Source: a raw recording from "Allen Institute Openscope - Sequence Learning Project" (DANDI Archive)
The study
Head-fixed mice on a wheel passively watch three 2 s natural movie clips (A, B, C) while two-photon microscopy images four visual cortical areas at two depths each. Random-order sessions with a grey screen come before and after training on the fixed order A-B-C. It asks whether cortical neurons come to predict a learned sequence, and whether this is common to several areas.

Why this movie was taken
One recording of many, not chosen for what it shows; a random-order session after 4 recorded training sessions, 69 min in. Awake female mouse 686385, 168 days, Cux2-CreERT2;Camk2a-tTA;Ai93(TITL-GCaMP6f); lateromedial visual cortex (LM), 255 µm deep. GCaMP6f in upper-layer excitatory neurons brightens when a cell fires. Left: fluorescence. Right: dF/F against each pixel's clip median, black 0% to white +32%; speckle is noise. 161 frames, 0-59.58 s, about 0.37 s apart, each averaging 4 raw frames; 1.17 µm pixels; authors' motion correction; cropped and smoothed. Onsets (s): B -1.2, 0.8, 2.8, 10.9, 28.9, 32.9, 34.9; C 4.9, 6.9, 8.9, 12.9, 14.9, 16.9, 20.9, 26.9, 30.9, 42.9, 46.9, 50.9, 58.9; A 24.9, 36.9, 38.9, 44.9, 48.9, 52.9, 54.9; grey 18.9, 22.9, 40.9, 56.9. Running (3 s means): near 0 to 15 s, 36-58 cm/s at 15-30 s, 0 at 30-36 s, then 18-55 except 5 at 51-54 s.

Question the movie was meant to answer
Does LM activity vary with the clip, grey screen or running, and in which cells?

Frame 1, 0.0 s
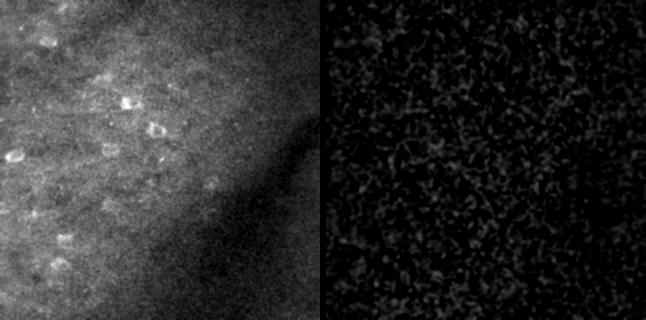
The tissue is the upper layers of mouse LM, a higher visual area that receives much of its input from V1. Its Cux2-lineage excitatory neurons carry GCaMP6f: spikes open voltage-gated calcium channels, calcium binds the sensor, and fluorescence rises within tens to hundreds of milliseconds, then fades over several hundred more. A single spike may be lost here, so visible flashes will mostly mean bursts. Roughly ten somata stand out, several as rings because the sensor fills the cytoplasm and is largely kept out of the nucleus. The haze between them is neuropil, the dendrites and axons of labelled cells, plus out-of-focus light. The dark diagonal band is probably a blood vessel or its shadow, so silence there says little about neurons.

The clips test visual drive, grey screen removes the movie's contrast, and running brings arousal and motor-related input, which in mouse visual cortex can raise or lower firing depending on the cell.

Now the mouse is almost still, partway through clip B, and the population is quiet relative to its own median: dF/F shows only speckle, with no soma-shaped rise. The bright rings therefore reflect resting calcium, sensor level or steady firing, not a fresh burst. Sparse firing is typical of upper-layer cortex.

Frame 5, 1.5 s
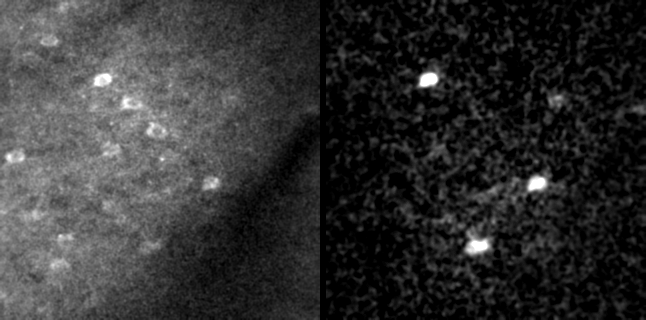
Different LM neurons fire at different moments, as expected if each responds to a particular feature of the movie. Late in the first clip B, a neuron in the upper right, near-invisible at rest, flashes at 0.4 s. It is dimmer by 0.7 s and only a trace afterward, as calcium is pumped out and unbinds from GCaMP6f. The neuron at the left edge rises briefly at 0.7 s.

Clip B restarts at 0.8 s. By 1.5 s three well-separated neurons are strongly active: one in the upper left, one beside the dark band and one below it that was silent a frame earlier. The first two build over several frames, the upper-left cell perhaps from around the restart itself, suggesting repeated spikes. A faint neuropil rise accompanies them, probably shared synaptic input.

The mouse is nearly still, so running is an unlikely cause. Spontaneous firing remains possible; visual drive predicts repeats near 2.4 s for the first cell and 3.5 s for the trio.

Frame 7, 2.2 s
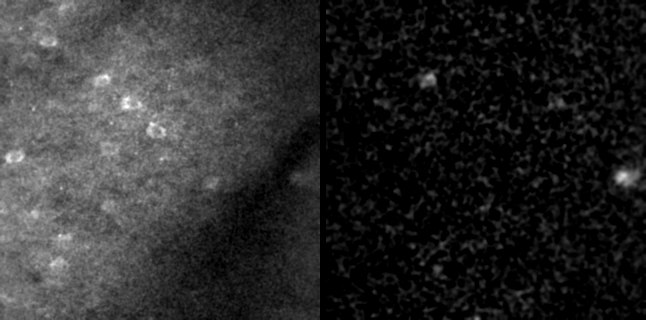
The active set turns over within clip B. The trio stops bursting while another LM neuron takes over, as expected if each cell responds to a brief passage of the movie rather than to the clip as a whole. By 1.9 s all three have dimmed sharply, and by 2.2 s only the upper-left soma keeps a faint signal. That fall over about 0.7 s fits calcium clearance and GCaMP6f unbinding with few new spikes. The weak neuropil rise fades too, so shared input has probably dropped.

A neuron at the right edge, beyond the dark band and silent at 1.5 s, flashes by 1.9 s, about 1.1 s into the clip. It is still clear at 2.2 s, only somewhat dimmer, perhaps because a few spikes continue. Its firing shows that labelled, active tissue lies beyond the band.

The mouse remains nearly still. If the clip drives this cell, it should fire again near 3.9 s; one pass cannot exclude spontaneous firing.

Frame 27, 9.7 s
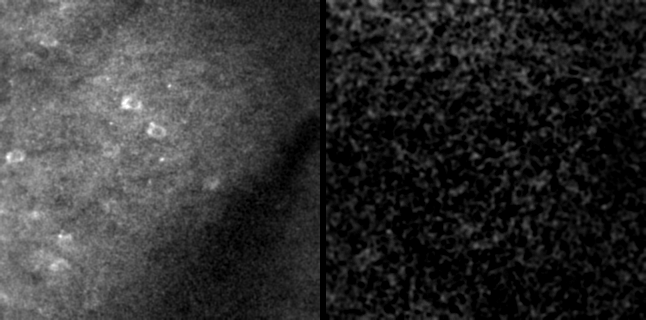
LM neurons keep firing in sparse bursts, but the repeat of clip B weakens the earlier idea of a clip-locked trio. At 3.4-3.7 s, the predicted time, none of the three shows a comparable burst, although two other upper-left somata flash at 3.7 s. The neuron beside the dark band instead fires from 4.1 s to a strong peak at 4.8 s, in the last part of B. Late B suits other cells better: the lower of the two central ring neurons rises at 2.6 s and again from 4.5 s, each time 1.7-1.8 s into the clip, and the upper-right neuron that fired late in the first B rises weakly at 2.6 s. A lower-left soma bursts at 4.5 s and is already fading at 4.8 s.

The central ring neuron is almost back to baseline at 5.6 s and bursts afresh at 6.0 s, 1.1 s into C. Its signal spares the nucleus, as expected for cytoplasmic calcium.

Soma firing then thins out, while the neuropil rises and sinks once per clip, peaking at 9.7 s, 0.8 s into C, about 2% above its median. The tissue does not shift, so shared visual input is the likely cause. The mouse stays nearly still, so none of this needs running.

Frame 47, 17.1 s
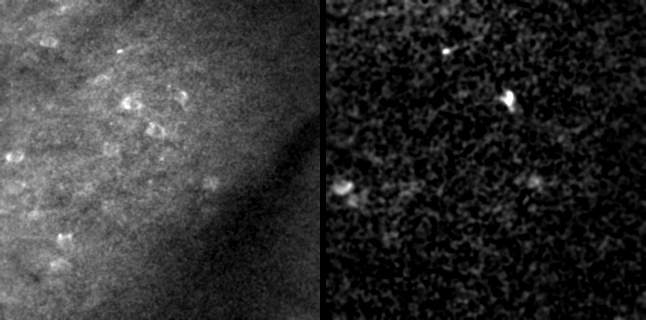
LM's firing strengthens around the time the mouse starts running, but clip restarts set much of its timing. In the still period, an upper-left soma rises faintly at 10.8 s and the cell beside the dark band at 11.5 s. The upper-right neuron rises weakly at 12.7 s, 1.8 s into B, its third rise late in that clip, so it may prefer that passage.

The upper-left neuron of the early trio fires weakly from 12.3 to 14.2 s, then bursts hard at 14.9 s as clip C restarts, its strongest event so far. At 15.3 s, 0.4 s into C, the neuron right of the central rings joins, with a weaker soma left of the rings, and neuropil reaches 2.6% above its median at 15.6 s. Running begins at about this time, so run onset and clip onset cannot be separated here. By 16.8 s these cells and the neuropil are back to baseline.

At 17.1 s, 0.2 s after the next C restart, the neuron right of the rings fires again and the neuropil rises again, now with running already under way. A neuron just below the left-edge ring cell and, weakly, the cell beside the dark band join. A tiny spot bright at 14.2 and 16.8 s, with a faint thread attached, is probably a dendrite or axon. Most somata stay quiet, arguing against uniform arousal.

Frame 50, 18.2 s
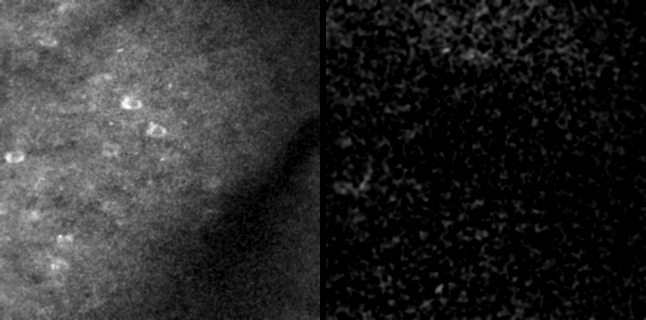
The coactive group is brief: LM fires a short burst after clip C restarts, then goes quiet although the mouse keeps running. By 17.5 s the neuron below the left-edge ring cell and the one beside the dark band have largely faded, while the neuron right of the central rings stays strong. Another soma, inward from the left edge, lights up only at 17.5 s, so the burst is staggered and not one shared volley. By 17.9 s only a trace remains in the strong neuron. The small process stays bright longer, dropping at 18.2 s.

Fading before the grey screen at 18.9 s rules out contrast loss as the cause, and continued running argues against simple running-driven firing. For the neuron right of the rings, a brief response to clip onset now fits best, since it also fired 0.4 s into the previous C; the other cells fired only once here, so chance remains open.

Neuropil falls from about 2% above its median at 17.1 s to its median at 18.2 s, the upper tissue last, with no lateral shift of the tissue. It fell the same way during the previous C, as expected if shared visual input is strongest just after a clip begins.

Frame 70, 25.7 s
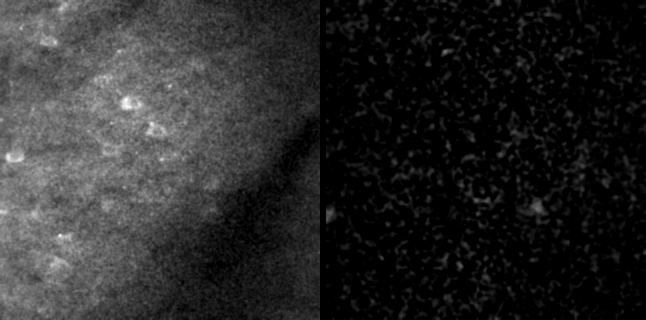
Loss of the movie lowers LM's shared drive, yet single neurons still burst in grey. A neuron near the upper edge and the one right of the central rings rise at 19.0 s, 0.1 s into grey, and peak at 19.4 s. The second fired within 0.4 s of the last two clip C restarts, so this may be a response to any abrupt change on the screen. The upper-edge cell, the stronger, decays over about 1.5 s.

Meanwhile neuropil sinks to 2% below its median by 19.7 s and stays low until 20.9 s; at 21.2 s, 0.3 s into the next C, it jumps to 1.4% above. Running continues throughout, so this fall and return probably follow the visual input.

In the second grey the pattern differs. Neuropil does not fall as far, and neither earlier cell responds at its onset, so grey alone does not drive them reliably. Instead a neuron near the dark band, unseen before, bursts strongly at 23.8 s, 0.9 s into grey, with processes radiating from it that are probably calcium-filled dendrites, and is nearly gone by 24.6 s. With nothing moving on the screen, internally generated or running-related input could drive it.

The small process above the central rings is bright at 20.9 s and again at 24.6-25.3 s without a bright soma nearby, so its parent cell probably lies outside this plane. Early in A no soma responds strongly.

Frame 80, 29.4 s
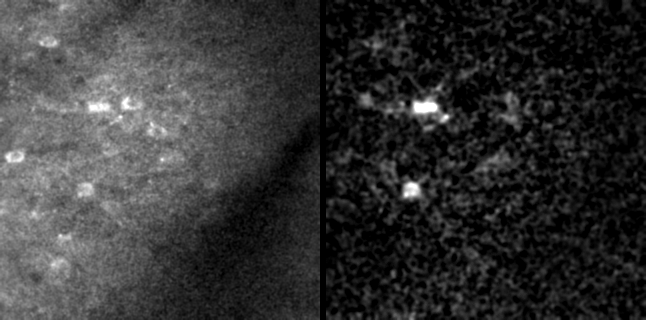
Clip B's restart at 28.9 s is followed by LM's strongest activity of this interval. By 29.4 s two neurons barely active at 28.7 s are bright: one just left of the central rings, the other lower left. Threads reaching out from the first are probably its dendrites, filled with calcium by back-propagating spikes, though fine processes passing nearby could look the same.

Neuropil rises with them to 2.5% above its median, as at 1.5 s after an earlier B restart, hinting at shared input. The trio from that pass does not reappear, so a fixed clip-B ensemble remains unsupported.

Before this, firing passes between cells. An upper-left-edge neuron flashes at 26.4 s, 1.5 s into A, and the left-edge ring neuron fires from 26.8 s in late A through 27.9 s in C. At 27.2 s, 0.3 s into C, the neuron right of the central rings fires again; its bursts have now followed three C restarts and one change to grey within half a second, which favours a response to abrupt visual change. A lower-left soma rises at 27.6 s, its neighbour peaks at 28.3 s, and an upper-left soma peaks at 29.0 s.

Fast running throughout cannot by itself set these staggered times, and the ring neurons keep their outlines, so focal drift is unlikely to explain the bright somata.

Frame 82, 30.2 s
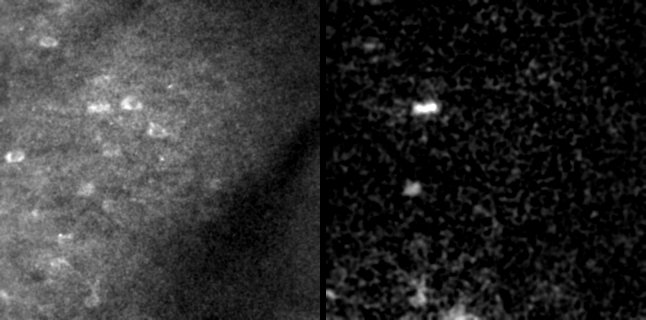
The two LM neurons recruited after clip B's restart now follow separate courses, so each probably fires its own spike train and not one shared volley. The lower-left neuron peaks at 29.8 s and drops sharply by 30.2 s, as expected when bursting ends and calcium is cleared. The neuron left of the central rings dims at 29.8 s, then partly recovers at 30.2 s, suggesting a second burst. Its adjoining threads have faded by 29.8 s, while the neuropil sinks more gradually, from 2.5% above its median at 29.4 s to about 1% at 30.2 s, so shared input is probably waning through the clip.

At 30.2 s, near the lower edge, a soma with an upward process, probably a dendrite, appears alongside a brighter patch and a regional haze, keeping the lower tissue's neuropil raised after the upper tissue has settled. Local firing and neuropil input are the simplest reading, since the ring neurons keep their outlines, but the mouse is stopping around now and a small change in depth cannot be excluded.

The right-edge neuron that fired 1.1-1.4 s into an earlier clip B stays silent at the matching time, weakening the idea that the clip reliably drives it.

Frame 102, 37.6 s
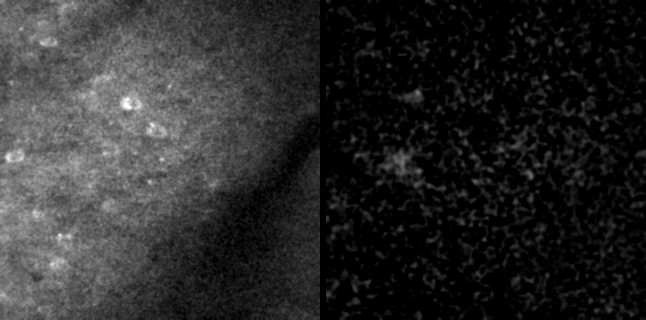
LM activity passes to another group late in B, then thins out although the movie continues. The left-edge ring neuron bursts at 30.5 s, 1.6 s into clip B, and again at 31.3 s in C, so its firing spans the clip change and does not point to C. A central ring neuron and the soma beside the dark band rise weakly.

The upper-right neuron shows the clearest sign of clip preference so far. It rises at 30.5 s, 1.6 s into B, and again at 34.3-34.6 s, 1.4-1.7 s into the next B, while other somata are near baseline. It also rose late in B at 0.4, 2.6 and 12.7 s and was not clearly raised outside that part of B and its decay, and it has now done so both in stillness and near running. It fails at 36.5 s, so the response is selective but not reliable.

The two neurons that burst 0.5 s after an earlier B restart stay silent at 33.5 and 35.4 s, so that response does not repeat. A neuron up and left of the central rings builds from 35.7 s to a peak at 36.5 s, late in B, and fades to a trace by 37.6 s. At 37.2 s, 0.3 s into A, a lower neuron left of the dark zone rises weakly. The hazy patch left of centre at 37.6 s, without a soma outline, could be neuropil input or an out-of-focus cell.

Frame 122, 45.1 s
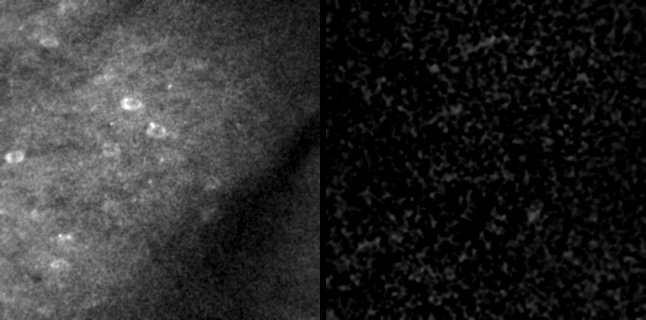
LM fires in three staggered groups, two of them tied to a change of stimulus. A neuron near the lower left edge bursts at 38.4-38.7 s, 1.5-1.8 s into A, with radiating processes that are probably its calcium-filled dendrites. After A restarts at 38.9 s, at least four other cells fire together at 39.1-39.5 s: two lower-left somata, the lower neuron that rose weakly 0.3 s into the previous A, and the neuron right of the central rings. A cell at the upper edge follows at 39.8 s.

Grey begins at 40.9 s. The neuron right of the central rings rises at 41.0 s and peaks at 41.3 s with its strongest burst yet, while a lower-left soma and one at the lower-left border fire too and the lower neuron rises weakly. Its upper-edge partner from the earlier grey change stays silent. Having fired just after changes to A, C and grey, the neuron right of the rings seems to report the change itself; an off-response specific to losing the movie is less likely.

These cells are quiet by 42.5 s, and neuropil lies about 2% below its median from 41.7 to 42.8 s. It recovers at 43.2 s, 0.3 s into C, and stays raised longest in upper tissue. Running continues and the tissue does not shift, so loss and return of visual input is the likely cause. At 45.1 s, just into A, no soma clearly responds.

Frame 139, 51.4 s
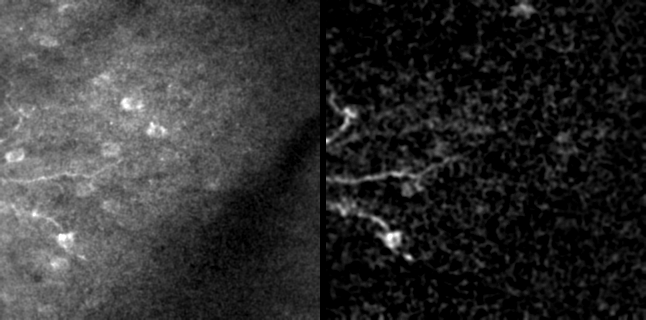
Clip A now recruits the same LM neuron on successive passes. The lower neuron that rose early in the two previous As bursts at 45.4 s, 0.5 s into A, and again at 49.5 s, 0.6 s into the next A, but stays silent in the C between them. A central ring neuron joins at 45.4 s and the ring just left of it bursts at 49.5-49.9 s. The upper-left-edge neuron that flashed late in A at 26.4 s fires strongly at 50.3-50.6 s, 1.4-1.7 s into A, with a diffuse patch near the dark band.

Between these, neuropil sinks about 2% below its median at 46.2 s, late in A, then rises after C begins; at 47.3 s the neuron right of the central rings responds again to a clip change, with lower-left somata that fade by 48.4 s. The left-edge ring neuron fires at 49.2 s and again at 50.3 s in A.

At 51.0 s, as C begins, three stretches of neurite start to brighten, and at 51.4 s they peak with the lower-left neuron that rose 0.4 s into the last C. Its attached processes are probably dendrites loaded with calcium by back-propagating spikes. The long neurite and the branched one by the left edge probably belong to other cells. The ring neurons keep their outlines, so real calcium entry is the simplest reading, although a small depth change as the mouse slows cannot be excluded.

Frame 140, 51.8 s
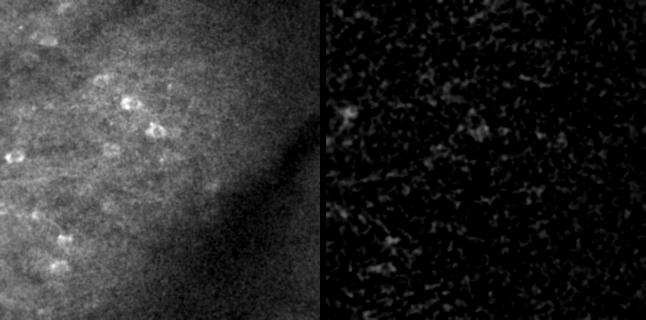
The long neurites and the lower-left neuron fade together as their brief calcium rise ends. They had started to brighten at 51.0 s and peaked at 51.4 s; by 51.8 s the horizontal neurite and the soma's own process keep about a fifth of their signal and the branched one near the left edge about half, and all are near baseline by 52.1 s. Such steps are steep but fit GCaMP6f in this tissue, where bursting somata often lose half to four fifths of their signal in a single frame.

The left-edge and central ring neurons look the same before, during and after, and the tissue does not shift sideways by more than a fraction of a cell, so a return of the focal plane is not needed to explain the fade. A small change in depth as the mouse slows cannot be excluded, since several processes rose and fell together. A shared input just after clip C began would do the same, and the lower-left neuron rose early in the previous C too, although one repeat does not establish a preference.

Neuropil also drops to just below its median although C is still playing, as it has in most earlier clips. A central ring neuron is slightly raised, too faintly to call a burst.

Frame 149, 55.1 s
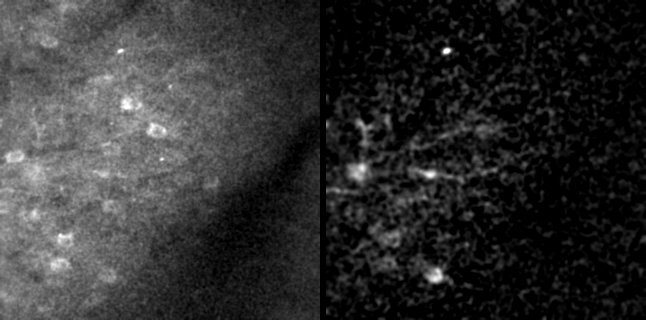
LM's input sinks late in clip C and returns with A, after which cells fire in sequence. Neuropil is about 2% below its median at 52.5 s and nearly 2% above it at 53.6 s. The lower central ring neuron bursts first, at 53.2 s, 0.3 s into A, while the lower neuron that has favoured early A rises only weakly. One lower-left ring cell bursts at 54.0 s, 1.1 s into A, and stays bright at 54.4 s. A second, near the left edge, lights up only at 54.4 s, 1.5 s into A, with a curved process that is probably a calcium-loaded dendrite; it looks like the cell that fired 1.5 s into A at 38.4 s. By 54.7 s both are nearly gone, as expected once spiking stops. This staggering suits responses to different moments of A, though running resumes around 54 s.

At 55.1 s, 0.2 s after A restarts, the lower neuron fires again, with a soma just inward of the left-edge ring, long neurites and a branched process. Neuropil rises too, so a shared clip-onset input is likely. The ring neurons largely keep their outlines; renewed running could still shift depth slightly. The tiny upper process is bright from 54.4 s, ahead of this group, so its calcium rise has a separate source.

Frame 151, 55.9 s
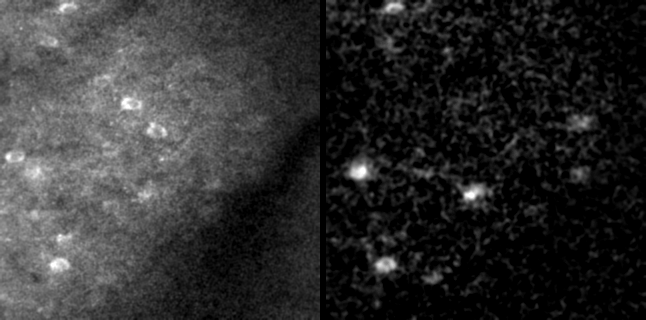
LM replaces one active group with another during the first second of clip A, while at least one neuron fires through the change. The lower neuron peaks at 55.5 s, 0.6 s into A, and drops abruptly by 55.9 s. It has fired this early in six of the last seven A passes, strongly in most, and its falls have been just as steep before, so calcium clearance after a short burst explains the drop. This is the best clip-A response in the field.

The soma just inward of the left-edge ring neuron strengthens by 55.5 s and stays bright at 55.9 s, outlasting the long neurites and branched process nearby, which fade over two frames; it is probably still spiking.

At 55.9 s, about 1 s into A, new somata light up: one below the central rings, one at the upper edge and the lower-left ring cell, with two weak patches near the dark band. The upper-edge cell also fired 0.9 s into A at 39.8 s, and the ring cell 1.1 s into the previous A, which hints at locking to this passage. The ring cell has fired about 1 s into C as well, at 27.9-28.3 s, so it is less selective. Running continues and remains a confound for cells seen only once. The tiny upper process fades to a trace, so its calcium rise has ended.

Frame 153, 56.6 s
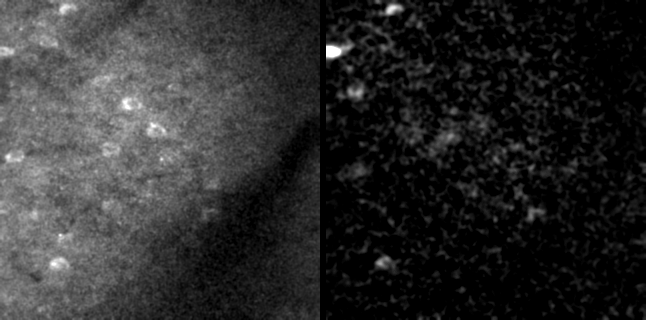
LM's active set turns over again late in clip A, with cells peaking in turn and not sharing one volley. The lower-left ring neuron that was rising at 55.9 s bursts hard at 56.2 s, 1.3 s into A, then falls to a weak signal by 56.6 s. The upper-left-edge neuron begins at 56.2 s and becomes the strongest cell at 56.6 s, so it probably added spikes over both frames. The upper-edge soma stays bright throughout, while the cell below the central rings is nearly gone by 56.2 s and the one inward of the left edge fades in steps, as expected from calcium clearance.

The upper-left-edge neuron has now fired 1.3-1.7 s into A on three of seven passes, at 26.4, 50.3-50.6 and 56.2-56.6 s, and not clearly at that point in any B, C or grey. A late-A preference is therefore likely, though it skips more passes than it answers. Running accompanied all three, so running may gate the response but cannot set its timing. All this precedes grey at 56.9 s, so loss of the movie cannot be the cause.

At 56.6 s a faint upper-left ring cell and a diffuse central patch appear; neuropil input or out-of-focus cells could explain these.

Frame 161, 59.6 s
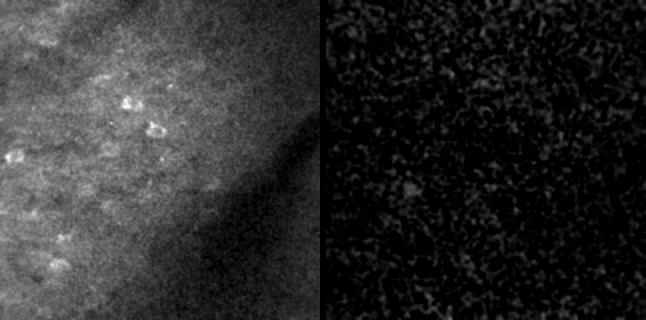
LM falls quiet once the movie is replaced by grey and begins a weak, diffuse recovery when it returns, although the mouse keeps running. At 57.0 s, just after grey onset, the upper-left-edge neuron has collapsed to a weak signal and the upper-edge soma is gone, as spiking stops and calcium clears; a lower-left ring cell and one left of centre stay weakly raised. At 57.3 s, 0.4 s into grey, the neuron right of the central rings shows only a faint rise with a thin process running through it, far below its bursts at two earlier grey onsets, so its response to a change of stimulus is well timed but very variable.

From 57.7 to 58.8 s no soma stands out and neuropil sinks to 1-1.6% below its median, then rises to about 0.5% above it at 59.2 s, 0.3 s into clip C.

This repeats the pattern around the greys at 18.9 and 40.9 s with the tissue in place and the mouse running each time, favouring loss and return of visual input over movement or locomotion. The grey at 22.9 s was weaker, and neuropil also dipped late in several clips, so grey deepens a fall that clips show as well. At 59.6 s one faint patch left of centre might be a soma, too weak to call a burst.

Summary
LM's upper-layer excitatory neurons combine visual input, mainly from V1, with local and state-related signals. Bursts open calcium channels and GCaMP6f brightens, then fades over several hundred milliseconds. Throughout, a few scattered neurons burst in turn while most stay quiet. Beneath them the neuropil rises 1-2.5% within a second of most clip onsets and sinks later in the clip. In early stillness a trio fired 0.7 s into clip B (1.5 s) but did not return as a group. Strong bursts followed C restarts as running began (14.9-17.1 s), a change to grey (19.4 s), mid-grey (23.8 s) and a B restart (29.4-30.2 s). Firing was sparse in stillness at 32-36 s. From 37 s, clip A brought repeated staggered bursts, partly from the same cells each time (39.1-39.5, 45.4, 49.5-50.6, 53.2-56.6 s). Long neurites lit up briefly at 51.4 and 55.1 s, most simply as dendritic calcium. Somata fell quiet in the last grey, and neuropil recovered when C returned (59.2 s).

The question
Yes, for some cells and for the neuropil. The upper-right neuron rose 1.4-1.8 s into five of seven B passes (0.4, 2.6, 12.7, 30.5, 34.6 s) and at no comparable point of another stimulus. A lower neuron fired 0.2-0.6 s into six of seven A passes, from 37.2 s on, and otherwise only weakly, in one grey after A. Both are unlikely by chance even among some thirty cells followed. The upper-left-edge neuron fired late in three of seven As, a weaker case. Timing was steadier than size, as in V1, where movie responses are precise in time but unstable in gain across weeks [PMC8397750]. Grey lowered neuropil by about 1.2% on average, clearly in three of four greys and with recovery at C; all four came during running. Neuropil in V1 responds to visual stimuli more reliably than single cells [PMC5519560]. Running is neither necessary for bursts (1.5, 31.3 s) nor enough to sustain them (18.2 s), and neuropil and the number of active cells differed little between running and still clips. With one minute of data, tuning remains provisional.

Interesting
1. The neuron right of the central rings burst 0.2-0.6 s after stimulus changes and almost never otherwise: after B, C and A onsets (15.3, 17.1, 27.2, 39.1, 47.3 s) and most strongly at two changes to grey (19.4, 41.3 s). It answers about a third of changes. It may signal abrupt visual change and not loss of the movie. Confidence is good for the timing, low for the cause. Many repeats of every transition, with and without running, would test it.

2. A tiny upper process brightened about ten times (among them 8.6, 14.2, 16.8, 20.9, 24.6, 38.4, 46.5, 54.7 s), often without a bright soma nearby and mostly during running. The calcium entry is probably real; its source is unknown. It could be an axon or dendrite of an out-of-plane cell, or a local dendritic event. Fast volumetric imaging with a sparse structural label could trace it to its parent.

3. Several strong bursts came from neurons almost invisible at rest (0.4, 19.4, 23.8 s). Bright resting cells were mixed: the upper central ring hardly changed, while the lower one (2.6, 4.8, 6.0, 45.4, 53.2 s) and the left-edge ring (26.8, 31.3, 49.2 s) burst repeatedly. Resting brightness therefore predicts bursting poorly and may reflect sensor level. Confidence is moderate, because dF/F favours dim cells. Targeted electrical recording with a calcium-insensitive reference label would test this.

